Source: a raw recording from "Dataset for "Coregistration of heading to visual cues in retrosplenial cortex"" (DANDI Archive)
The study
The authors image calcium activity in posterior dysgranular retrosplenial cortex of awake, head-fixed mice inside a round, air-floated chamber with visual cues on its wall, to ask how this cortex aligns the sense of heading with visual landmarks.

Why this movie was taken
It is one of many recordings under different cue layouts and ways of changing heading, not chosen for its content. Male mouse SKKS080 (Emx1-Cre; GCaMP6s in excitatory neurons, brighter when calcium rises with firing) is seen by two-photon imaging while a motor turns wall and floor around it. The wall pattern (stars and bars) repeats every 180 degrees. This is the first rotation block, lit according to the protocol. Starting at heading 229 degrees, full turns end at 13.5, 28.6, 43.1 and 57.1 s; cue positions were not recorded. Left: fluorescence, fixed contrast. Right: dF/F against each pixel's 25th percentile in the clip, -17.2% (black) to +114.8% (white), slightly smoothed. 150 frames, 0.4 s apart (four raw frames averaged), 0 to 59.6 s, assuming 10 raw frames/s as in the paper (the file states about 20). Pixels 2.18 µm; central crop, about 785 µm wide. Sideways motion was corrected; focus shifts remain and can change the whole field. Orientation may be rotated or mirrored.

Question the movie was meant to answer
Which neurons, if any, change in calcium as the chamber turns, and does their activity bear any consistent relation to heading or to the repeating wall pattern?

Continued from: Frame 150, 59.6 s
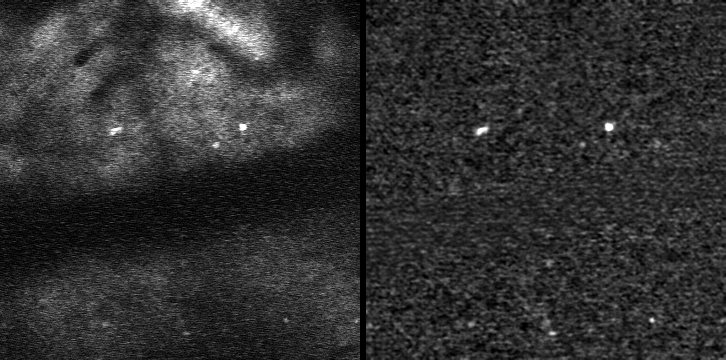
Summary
Retrosplenial cortex combines visual landmarks with an internal sense of direction. Here excitatory neurons report firing through GCaMP6s while walls and floor turn around a fixed head, so vision and paws signal rotation but the vestibular organs do not.

Over four turns, activity stayed sparse and shifted between small sets of compact sites, probably cell bodies or thick processes, on both sides of the dark band. Many sites fired repeatedly from fixed positions. One beside the band was active from about 1 to 8 s, again at 11 to 13 s and 40 to 43 s. Two neighbours peaked together near 10.8 s but faded separately; one of them then burst repeatedly from 16.4 to 22 s and again near 50 and 56 s. The site farthest from the band was strong from 23 to 28 s and near 42 s. Most rises were abrupt and most fades took a second or so, as GCaMP6s allows. Depth or brightness settled mainly in the first 2 to 3 s, and later field-wide brightening was small.

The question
Many sites clearly change calcium. Most show no consistent relation to heading or pattern: the strong first site fires at unrelated headings, and the farthest site, late in three turns, also fired at 17.2 s and barely rose near 54 s.

One edge site is different. All four of its strong bursts, near 6.0, 12.8, 20.4 and 56.4 s, began near headings 29 or 211 degrees, the same phase of the repeating wall pattern. It was silent or weak on the four passes between. Such half-turn repetition was not matched in 20,000 random realignments of its trace. In another recording of this mouse under the same pattern (rec_16005613), the same spot again burst near 201 to 225 and 34 to 42 degrees; under a single cue (rec_16005612) it fired about once. A pattern-related response there is therefore likely, though intermittent. A second edge structure, 85 µm away, shows no such relation. Unrecorded cue positions, and any feature of the motion that repeats each half turn, leave the cause open.

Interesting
1. The edge site may be a two-fold-tuned neuron or process. Rat dysgranular retrosplenial cortex contains cells with two opposite preferred directions after exploring a rotationally symmetric space (PMC6055052). Visual drive by the repeated bars or stars is the simpler explanation. Confidence is moderate for the pattern relation, low for the mechanism. Test: make one half of the wall unique, turn the lights off, and vary motor speed.

2. A small ensemble may recur. Six sites, on both banks, are active at both about 11 to 12 s and 42 to 44 s, but not at the matching phase between. This could reflect shared input, arousal or chance; resemblance this strong arose in about one in seven shuffles. Confidence is low. Test: longer recordings with pupil and running, with and without rotation.

3. Neighbours about 70 µm apart beside the band switch between shared and alternating activity: together near 10.8 s, then one after the other from 55 to 59.6 s. This could reflect changing input or local inhibition. Their positions repeat within 2 µm, so identity is fairly secure; the mechanism is not. Test: volumetric imaging, then single-cell photostimulation.

